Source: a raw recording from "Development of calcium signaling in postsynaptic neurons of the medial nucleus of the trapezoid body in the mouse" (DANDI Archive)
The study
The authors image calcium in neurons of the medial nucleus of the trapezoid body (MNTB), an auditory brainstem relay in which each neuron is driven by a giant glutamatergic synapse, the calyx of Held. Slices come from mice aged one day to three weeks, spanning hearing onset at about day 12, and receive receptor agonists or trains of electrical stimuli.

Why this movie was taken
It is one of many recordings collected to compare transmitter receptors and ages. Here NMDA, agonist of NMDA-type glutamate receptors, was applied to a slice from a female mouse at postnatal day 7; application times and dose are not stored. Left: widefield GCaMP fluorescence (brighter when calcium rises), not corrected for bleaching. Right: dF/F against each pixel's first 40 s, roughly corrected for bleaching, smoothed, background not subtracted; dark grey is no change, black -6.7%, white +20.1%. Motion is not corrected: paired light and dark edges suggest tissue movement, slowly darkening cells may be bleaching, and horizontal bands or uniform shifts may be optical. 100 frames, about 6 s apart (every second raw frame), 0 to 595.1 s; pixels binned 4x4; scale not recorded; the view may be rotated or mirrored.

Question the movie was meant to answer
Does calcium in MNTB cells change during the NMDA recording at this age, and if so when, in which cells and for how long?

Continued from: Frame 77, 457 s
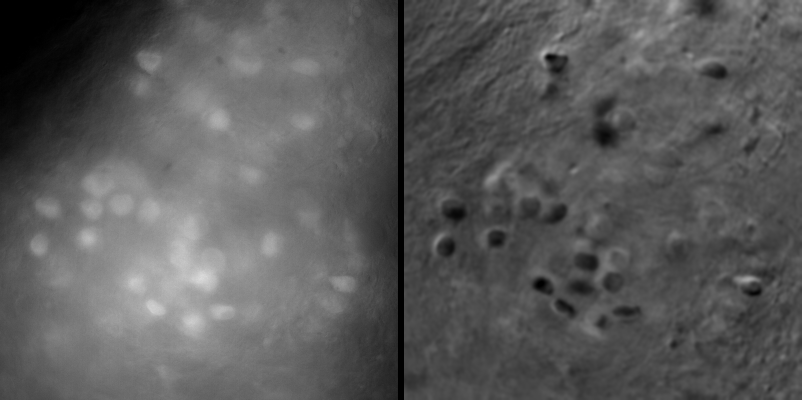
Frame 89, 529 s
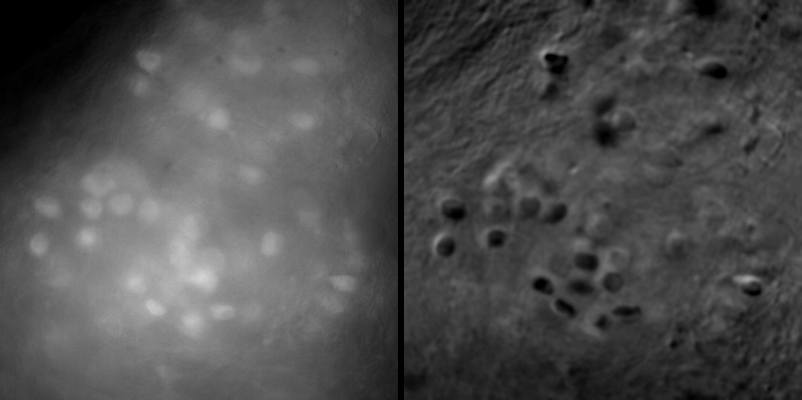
The tissue is close to the end of its recovery: the diffuse calcium signal drifts down to about a fifth of its peak rise or less, and no soma begins a new rise. This late level is uncertain, because the bleaching correction assumes that the last part of the recording equals baseline. The slow decline therefore cannot be divided exactly between clearance and bleaching.

The sharp upper neuron and the soma toward the right keep the same faint outlines, and the rims of the rounded left-cluster soma and the central responder also persist. Rims this steady through a general decline are hard to explain by slow calcium clearance and probably reflect displacement, with lasting swelling possible.

From about 517 s the upper and lower tissue darken together while the middle changes less. Cells and cell-free background share this shift, so it is probably optical, and the deeper dark of the sharp upper somata is not evidence of falling calcium. Without a second agonist challenge, the lack of new activity cannot distinguish washout from receptors that remain desensitized.

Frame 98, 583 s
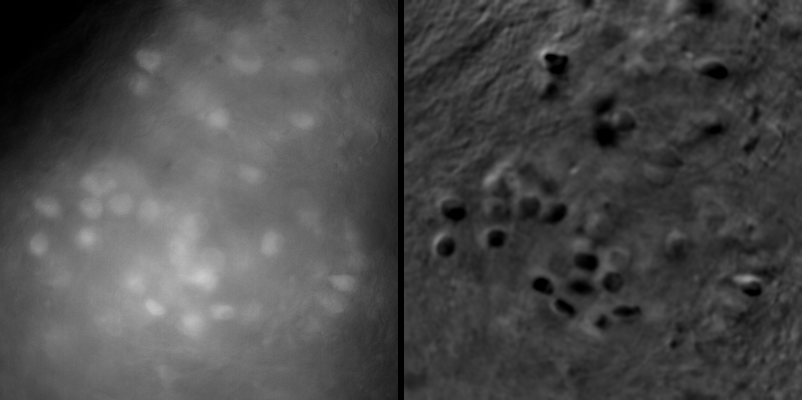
The tissue is back near its corrected baseline by 583 s: no soma starts a new calcium rise, and the outlines of the former responders keep their shape. The upper and lower tissue are dark at 553 s and recover by 559 s, then the field dims slightly as a whole at 583 s. Responders, unresponsive cells and background share these shifts, so they are probably optical.

The long decline fits one episode of calcium entry with two time scales. A subset of somata rose from about 150 s in staggered order, most standing above half of their own peak for about 60 to 100 s. The tissue around them brightened more slowly, peaked at about 250 s and took until about 385 s to lose half of its rise. NMDA receptor activation is the likeliest cause. The diffuse part probably sums out-of-focus cells and neuropil. In rat pups of this age calyx terminals also carry functional NMDA receptors (PMC5541344), so presynaptic calcium could contribute if terminals hold reporter. The many sharp somata without a clear rise of their own may lack effective receptor drive, or bleaching and overlying light may have hidden small rises.

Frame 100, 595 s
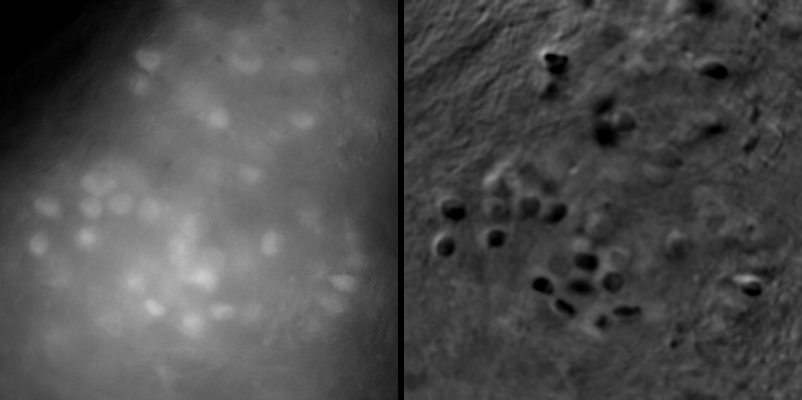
The neurons end the recording quiet: over these last 12 s no soma begins a calcium rise, and the faint outlines of the former responders stay as they were. The small remaining dimming is common to cells and background and is probably optical or bleaching.

The movie therefore supports one slow episode of calcium entry at this age, selective among the sharply visible somata but general in the tissue around them, with a decline lasting several minutes and no reactivation. NMDA receptor activation, perhaps amplified by voltage-gated channels, remains the likeliest cause. However, two neurons had already risen within the first minute, so some cells can change independently of the later, wider recruitment. Whether calcium returned exactly to its starting level is not shown. Without correction, middle-tissue fluorescence ends about where it stood before the response, despite several further minutes of bleaching exposure. The persistent dark somata and rims probably reflect bleaching and displacement or swelling, so they cannot settle it or show whether those dark cells truly lacked a response.

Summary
MNTB neurons receive glutamate from calyces of Held. NMDA receptors can admit calcium directly, and the depolarization can open voltage-gated channels, while pumps, exchangers and stores end the rise. Two somata brightened slightly within the first minute. A wider response began at about 150 s in the bottom central-cluster and right-edge neurons and in the lower tissue, and the sharp neuron of the upper group jumped at 180 s. Dim somata in the left and central clusters and toward the right followed from about 190 to 204 s, and a blurred upper soma from about 204 s, distinct by 222 s. The tissue between cells brightened too, from its lower and left margins toward the top, by roughly 5 to 20% depending on region, peaking at about 250 s. This uneven spread is probably calcium in neuropil and out-of-focus cells; only the brief bands and steps are optical. Somata fell first. The diffuse signal kept about three quarters of its rise at 307 s, half at about 385 s and a quarter at 457 s. No renewed rise appeared through 595 s. Many sharp somata showed no clear rise of their own.

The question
Mostly answered. Calcium probably rises in a subset of visible MNTB somata and in the surrounding tissue during this postnatal day 7 NMDA recording. Somatic onsets ran from about 150 to 205 s, and most responders stood above half of their own peak for about 60 to 100 s, whereas the tissue response lasted several minutes. Attribution to NMDA is likely: other NMDA recordings of the series, and an AMPA recording from the same mouse, begin to brighten at about 150 to 170 s too, as if agonist were added on a common schedule. It remains unproven, because application times are missing and no vehicle or antagonist control was available. Full recovery is not established, since the bleaching correction sets the end to baseline and uncorrected middle-tissue fluorescence ends about at its pre-response level despite further bleaching. Non-responders cannot be counted reliably, because bleaching, movement and overlying light hide small rises.

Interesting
1. Several responders were dim or blurred at rest, whereas most bright, sharp somata gained nothing clear beyond the haze lying over them. In another postnatal day 7 NMDA recording, blurred cells also brightened while bright, sharp ones mostly did not. The bright cells might have high resting calcium, damage near the slice surface or fewer receptors. Moderate confidence in the pattern, low in its cause. Test with a viability dye, a ratiometric indicator and a final high-potassium or ionomycin challenge.

2. One blurred soma began to fade at 168 s, lost about two thirds of its fluorescence above local background by 204 s and about nine tenths by 307 s, while its touching neighbour brightened; it never returned. It could have lost membrane integrity and leaked reporter, or moved out of focus. The loss is clear, the cause is not. Test with z-stacks, a calcium-insensitive fluorophore and propidium iodide.

3. Recruitment was staggered by about a minute and the tissue signal advanced across the slice, latest in the upper tissue. Slow agonist access could explain this, as could differences in magnesium block or receptor number. Good confidence in the stagger, low in its cause. Test by reversing the perfusion direction, co-perfusing a dye, using local NMDA puffs, and repeating in low magnesium, with the NMDA antagonist D-AP5 as control.

